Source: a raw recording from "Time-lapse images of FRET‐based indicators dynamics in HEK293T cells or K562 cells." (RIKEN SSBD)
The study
Clustered protocadherins are cell-surface adhesion proteins involved in neuronal self-recognition. Live human HEK293T cells expressing mouse protocadherin γB2, or a chimera with EC2-EC3 from γA3, without the intracellular domain and carrying a FRET donor or acceptor in the ectodomain, were mixed and imaged 24 h later. The collection compares original with optimized linkers and matched with mismatched pairs.

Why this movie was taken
It is one recording of the matched γB2-γB2 pair with optimized linkers. One population carries mTurquoise2 (donor) in EC1, the other Venus (acceptor) in EC5. Top, cyan: donor, 405 nm excitation. Bottom, yellow: acceptor excited directly at 515 nm, not a FRET channel. Both show the same 27.6 x 7.2 µm field at a cell-cell contact, in one confocal plane; 60 frames, about 1.04 s apart, 0 to 61.4 s. Between frames 10 (9.4 s) and 11 (10.5 s), a 515 nm pulse was aimed at an undrawn 2.8 µm circle, centred 76% from the left and 42% from the top of each panel. In this assay, donor brightening there would indicate FRET. Lightly smoothed, enlarged 3x, no drift or fading correction; the brightest donor pixels saturate, so changes there may be hidden.

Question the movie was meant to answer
Do donor and acceptor signals change in or outside the targeted circle after the pulse, and how do they behave over the following minute?

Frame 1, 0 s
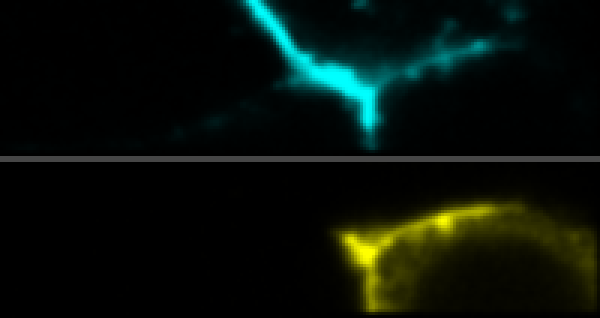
Two populations of HEK293T cells are meeting here, held together by the matched adhesion protein γB2. In clustered protocadherins generally, EC1-EC4 of molecules on opposing membranes bind head-to-tail, EC1 against EC4 and EC2 against EC3, while cis contacts near the membrane help build them into larger lattices. That geometry should bring mTurquoise2 in EC1 of one partner near Venus in EC5 of the other, allowing FRET. The 515 nm pulse should bleach Venus locally. Donors that had been passing energy to it should then brighten, and intact Venus may diffuse in if the molecules are mobile.

Before the pulse, the contact is already established. Donor and Venus coincide at a junction where several membranes meet, on a short limb below it, and along a thinner, beaded arm that follows the curved edge of the Venus cell. That overlap fits trans-engaged γB2, but does not by itself prove binding or FRET. The thick donor band leading away from the junction largely lacks Venus, so it is probably a contact between donor cells. Fainter Venus inside its cell is probably protein in the secretory pathway, around a dark region that may be the nucleus. The target covers part of the arm, including a bright Venus punctum; donor there is dim enough for a rise to show.

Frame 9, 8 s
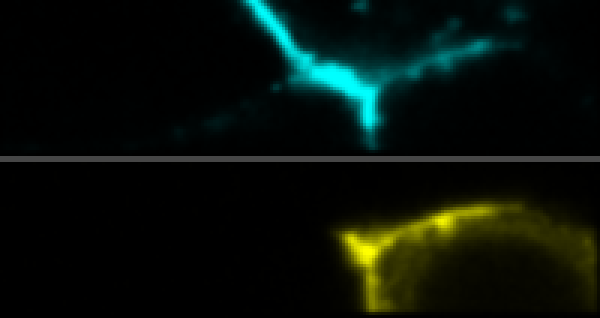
The contact is at steady state in the seconds before the pulse. Along the junction, the lower limb and the arm, donor and Venus keep the same distribution, and the Venus punctum in the target stays at the membrane with only slight changes of outline. γB2 is therefore neither visibly accumulating at the contact nor leaving it on this timescale. This fits protein held by adhesion to the partner cell, but a steady pattern could also hide individual molecules exchanging within it, which the bleach can test.

The small donor spots just beyond the arm, on the donor-cell side, do shift and change shape slightly, as does the faint texture of Venus inside its cell. These are probably vesicles or small membrane folds moving through the focal plane. In the target, mTurquoise2 averaged over the area holds within about 1%, while Venus slips by about 4% over eight seconds, probably slow bleaching by imaging. This is a usable baseline: a step in donor of even a few percent after the pulse would stand out.

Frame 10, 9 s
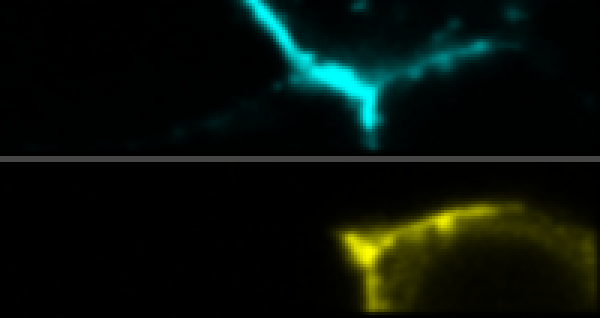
The contact has not visibly changed in this last frame before the pulse. γB2 stays in place at the junction, the lower limb and the arm, with donor and Venus still side by side, and the Venus punctum in the target remains at the membrane. Small differences in the punctum's outline and in the donor beads along the arm are no larger than earlier flicker, so they do not indicate binding, release or transport.

This tells us that routine imaging is not causing an obvious step loss of Venus or rise in donor at the target. Any abrupt change in the next frame can therefore be set against a stable contact. The steady pattern still cannot separate γB2 locked in trans complexes from γB2 that exchanges while the total stays constant, nor show whether the donors on the arm are quenched by FRET.

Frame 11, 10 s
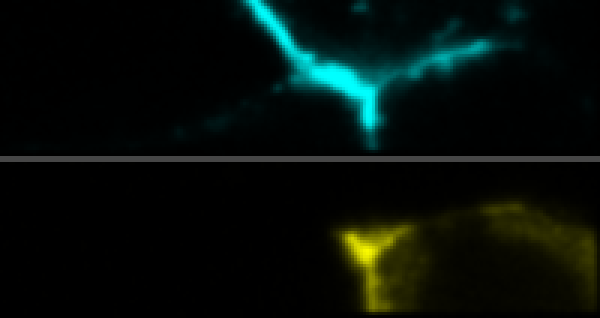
The pulse has destroyed Venus fluorescence on the targeted stretch of γB2 contact, while the adhesion itself appears intact. The arm loses about 90% of its Venus within one frame, including the bright punctum, and Venus just inside the cell falls by about 80%. The junction and lower limb lose under a tenth, and the far end of the arm, just past the target, dims but stays visible. Such an abrupt, local loss is photobleaching, not γB2 leaving the membrane, and the donor arm still follows the same path.

In the same one-second step, mTurquoise2 on the bleached arm jumps by about a third, far beyond its 1-2% frame-to-frame variation, and becomes more continuous. The rise is confined to the target and its immediate flanks; donor spots off the arm do not clearly brighten. This is the response expected if donors had been passing energy to Venus on trans-bound γB2 and are now dequenched, with an apparent FRET efficiency near 24%. Direct photoactivation of donor or conversion of Venus could mimic it, but donor at three mismatched contacts in this dataset changes by no more than about 1% after a similar bleach. Intact Venus has not visibly refilled the gap yet.

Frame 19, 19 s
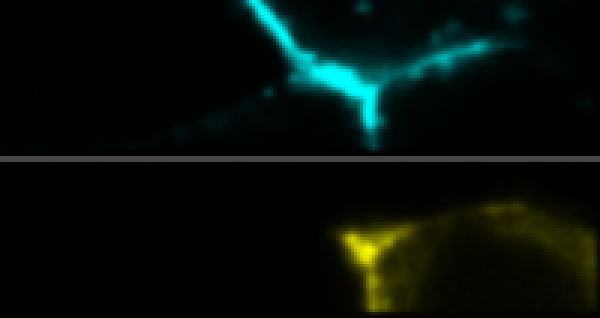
The γB2 contact keeps its shape over these nine seconds, and the bleached stretch of membrane regains almost no Venus. The thin, dim Venus line along the cell edge is mostly fluorescence that survived the pulse. It strengthens slightly in the first few seconds and then stalls, for a gain of only about 3% of what was lost, which could be a little γB2 diffusing in or Venus returning from a dark state. The bright punctum has not re-formed, so most of the original pool looks slow to exchange. Just beneath the gap, inside the cell, Venus begins to creep back while it fades elsewhere in the cytoplasm, probably as unbleached protein mixes into the bleached secretory pool.

mTurquoise2 on the targeted arm stays about 30% above its pre-pulse level. That persistence strengthens the dequenching reading, because a passing fluctuation of the beads would have relaxed. Away from the target, a small donor spot at the donor-cell edge shifts about half a micrometre from the junction, probably a vesicle or membrane fold.

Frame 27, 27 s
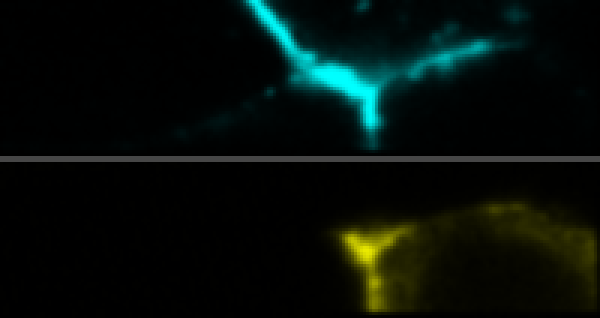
The bleached stretch of γB2 contact has hardly refilled, so most of the Venus-tagged protein there is exchanging slowly. A thin, dim Venus line still spans the gap along the cell edge. It is no stronger than eight seconds ago, while the junction and the far end of the arm remain clearly brighter and the lost punctum does not re-form. Free membrane proteins would usually make visible headway across a gap this small in about 17 s; even LI-cadherin engaged at HEK293 contacts moves at about 0.12 µm²/s (PMC3478510). Trans binding plus lateral assembly could hold γB2 here: the related γB4 without its intracellular domain forms ordered arrays at HEK293 contacts (PMC11830823). Membrane recovery is also only a few percent at mismatched contacts in this dataset, however, so slow exchange alone is not evidence of matched trans binding, and limited supply from the narrow arm could contribute.

mTurquoise2 on the targeted arm stays about a third above its pre-pulse level, as dequenching predicts with Venus still missing. Venus inside the cell fades slightly away from the target, probably from imaging, yet continues to rise faintly beneath the gap.

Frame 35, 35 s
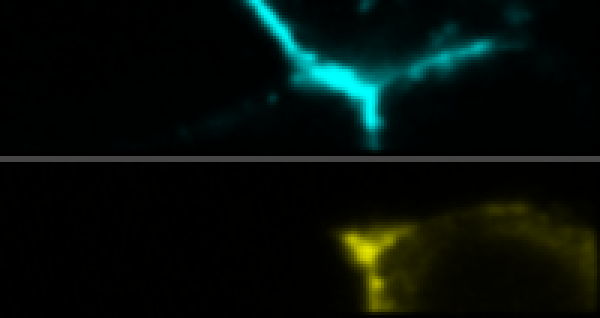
The γB2 contact stays in place, and the bleached stretch is still largely empty of Venus about 25 s after the pulse. The thin Venus line across the gap has not strengthened, and the bright punctum has not returned. Venus at the far end of the arm, well outside the gap, looks slightly dimmer too. That probably reflects slow bleaching by imaging, which would mask a little recovery, so the nearly flat gap supports a mostly slow-exchanging pool without proving that it is immobile.

mTurquoise2 on the targeted arm stays about a third above its pre-pulse level, which still fits dequenched donors with few intact acceptors nearby. On the lower limb, Venus gathers into a distinct spot, going from about 1.2 to 1.5 times as bright as the limb just below it. It lies beside a small donor bulge that was already there and changes less. The spot may be a local γB2 cluster, a vesicle at the membrane, or a fold coming into focus. A small donor spot away from the contact drifts about a quarter of a micrometre, probably a vesicle or membrane protrusion.

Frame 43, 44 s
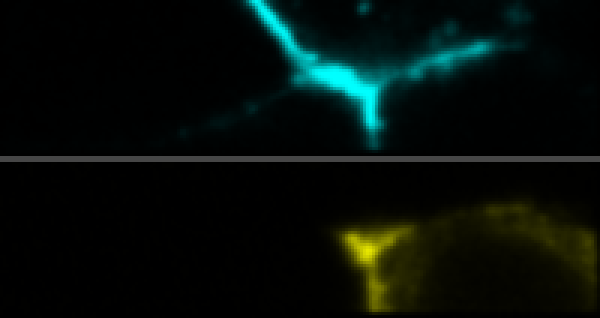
The bleached stretch of γB2 contact still has not refilled with Venus, 34 s after the pulse. Venus at the arm's far end also continues to fade, so imaging loss may hide some recovery. mTurquoise2 on the targeted arm stays about a third above its pre-pulse level, still compatible with dequenching.

The clearest activity is on the donor side, away from the Venus contact. A small donor spot stays almost still until about 40 s, then travels roughly 1 µm away from the junction in four seconds, following the faint cell edge. A thin donor strand then becomes visible between it and the junction. This could be a vesicle carried by motors or a membrane fold sliding along the edge, with the strand perhaps a tether or edge entering focus.

On the lower limb, the Venus spot disperses after about 40 s and the limb evens out, while the donor bulge beside it remains. The two signals do not change together, which argues against a single shared fold and suggests a transient gathering of Venus-tagged γB2 or a vesicle passing close to the membrane.

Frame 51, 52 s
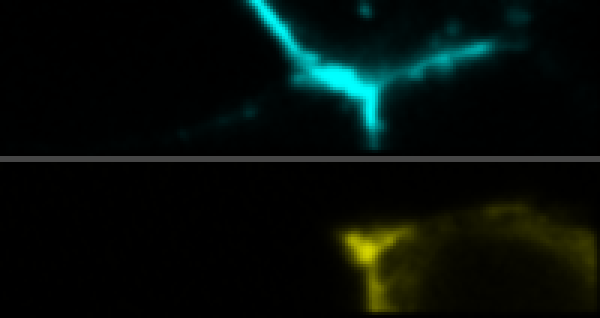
The bleached stretch of γB2 contact remains nearly empty of Venus 42 s after the pulse, while the adhesion keeps its shape. The faint line across the gap has not grown and the punctum has not re-formed. Venus at the unbleached junction is also slightly dimmer, so ongoing imaging loss still sets a limit on how much slow exchange could be seen. mTurquoise2 on the targeted arm stays about a third above its pre-pulse level with no decline. Lasting dequenching explains this simply, because the acceptors that were bleached have not been replaced.

On the donor side, the spot that travelled earlier has almost stopped, and the thin strand between it and the junction fades within about four seconds. The strand was therefore transient, probably a membrane edge or fold passing through the focal plane, or a tether that thinned or retracted. The donor bulge on the lower limb persists.

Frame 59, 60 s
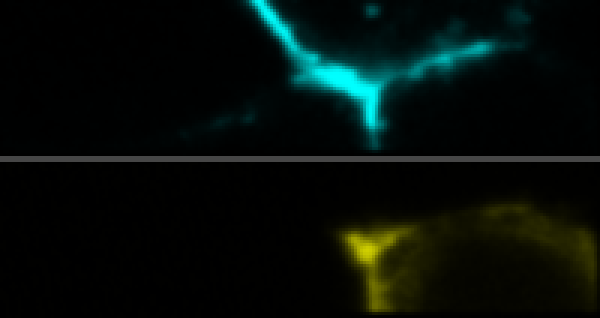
By the end of the minute, the γB2 contact has kept its shape, and the membrane of the bleached stretch remains largely without Venus 50 s after the pulse. The line across the gap is no stronger and the punctum has not returned, although Venus at the junction lies close by. Beneath it, Venus inside the cell has regained roughly a fifth of its loss, so the residual membrane line now barely stands out. The intracellular pool mixes, while most γB2 at the surface exchanges slowly, perhaps because trans and lattice contacts restrain it. Fading of Venus elsewhere still leaves room for a small, masked recovery.

mTurquoise2 on the targeted arm is still about a third above its pre-pulse level. This lasting rise, which is absent from mismatched pairs in the same dataset, supports FRET and close trans pairing at the contact.

The donor cells' edges stay active: a small spot above the junction drifts about 0.3 µm, and the spot that travelled earlier creeps on by a similar distance and remains visible. These small movements do not disturb the contact.

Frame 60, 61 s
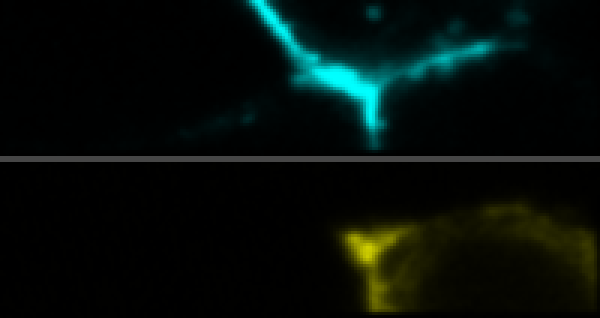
The γB2 contact does not visibly change in this last one-second step. The junction, lower limb and arm hold their shape, and the bleached stretch of membrane still lacks most of its Venus 51 s after the pulse. mTurquoise2 along the targeted arm remains about a third above its pre-pulse level, so the donors show no late return. Together these fit γB2 that exchanges slowly at the contact, with its donors left without nearby intact acceptors. The evidence for FRET is the sharp donor step at the pulse and its persistence, not anything added in this frame.

The donor spot that travelled along the cell edge is still visible in the same place, and the donor bulge on the lower limb also persists.

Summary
Two HEK293T populations adhere through matched γB2. In clustered protocadherins generally, opposing EC1-EC4 domains pair head-to-tail, which should bring mTurquoise2 on one cell near Venus on the other. From 0 to 9.4 s the contact was steady: donor and Venus shared the junction, lower limb and curved arm, with a bright Venus punctum in the target. By 10.5 s the pulse had bleached about 90% of Venus on the targeted arm and about 80% just inside the cell. The arm kept its path, so adhesion outlasted the loss of fluorescence, and its mTurquoise2 jumped by about a third in that one step. The residual Venus line across the gap gained only about 3% of the loss, within the first several seconds, and the punctum did not re-form. Donor stayed near its post-pulse level through 61.4 s while Venus elsewhere slowly faded, probably from imaging. The likely picture is γB2 paired across the contact and exchanging slowly, with its donors left short of intact acceptors.

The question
The movie answers this clearly for the target. Venus drops abruptly between 9.4 and 10.5 s, then barely recovers on the membrane through 61.4 s. Outside the target, the junction and lower limb lose under a tenth of their Venus at the pulse, then fade gradually; Venus just past the target dims more. Donor rises by about a third on the targeted arm at 10.5 s, against 1-2% variation beforehand, and shows no return by 61 s. The rise is confined to the target and its flanks. That direction, size and persistence fit dequenching, with an apparent FRET efficiency near 24%. Light used to bleach the acceptor can itself brighten cyan proteins by 10-15% or convert yellow ones (PMC3072413). However, three mismatched contacts in this dataset change by about 1% or less after a similar bleach, while two other matched contacts rise by about 28% and 34%. Saturation hides donor changes at the junction, so it is a poor control. Absolute efficiency would need correction for the Venus that survived.

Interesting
1. Intracellular Venus beneath the gap regains roughly a fifth of its loss by 61 s, while the membrane gains about 3%. Secretory γB2 probably mixes faster than surface γB2. Confidence is high that the two differ here, moderate on the cause. Membrane recovery is also only a few percent at mismatched contacts in this dataset, so slow exchange cannot be credited to matched trans binding alone; cis assembly, limited supply, or Venus cells binding their own kind could contribute. An ER marker, longer recovery and cis- or trans-deficient mutants would test it.

2. Donor is strongest on a band largely lacking Venus, probably a donor-donor contact. γB2 may accumulate there through the same matched binding, or two donor membranes and higher expression may simply add signal. Confidence is moderate that it is a donor-donor contact, low on the cause. Labelling each donor cell differently and comparing binding-deficient mutants would help.

3. A donor spot travelled about 1 µm in roughly four seconds, from about 40 s, and a thin strand briefly appeared behind it. It could be a transported vesicle or a sliding membrane fold. Confidence is high for the movement, low for its identity. A membrane dye, faster z-stacks and microtubule or actin inhibitors would distinguish them.

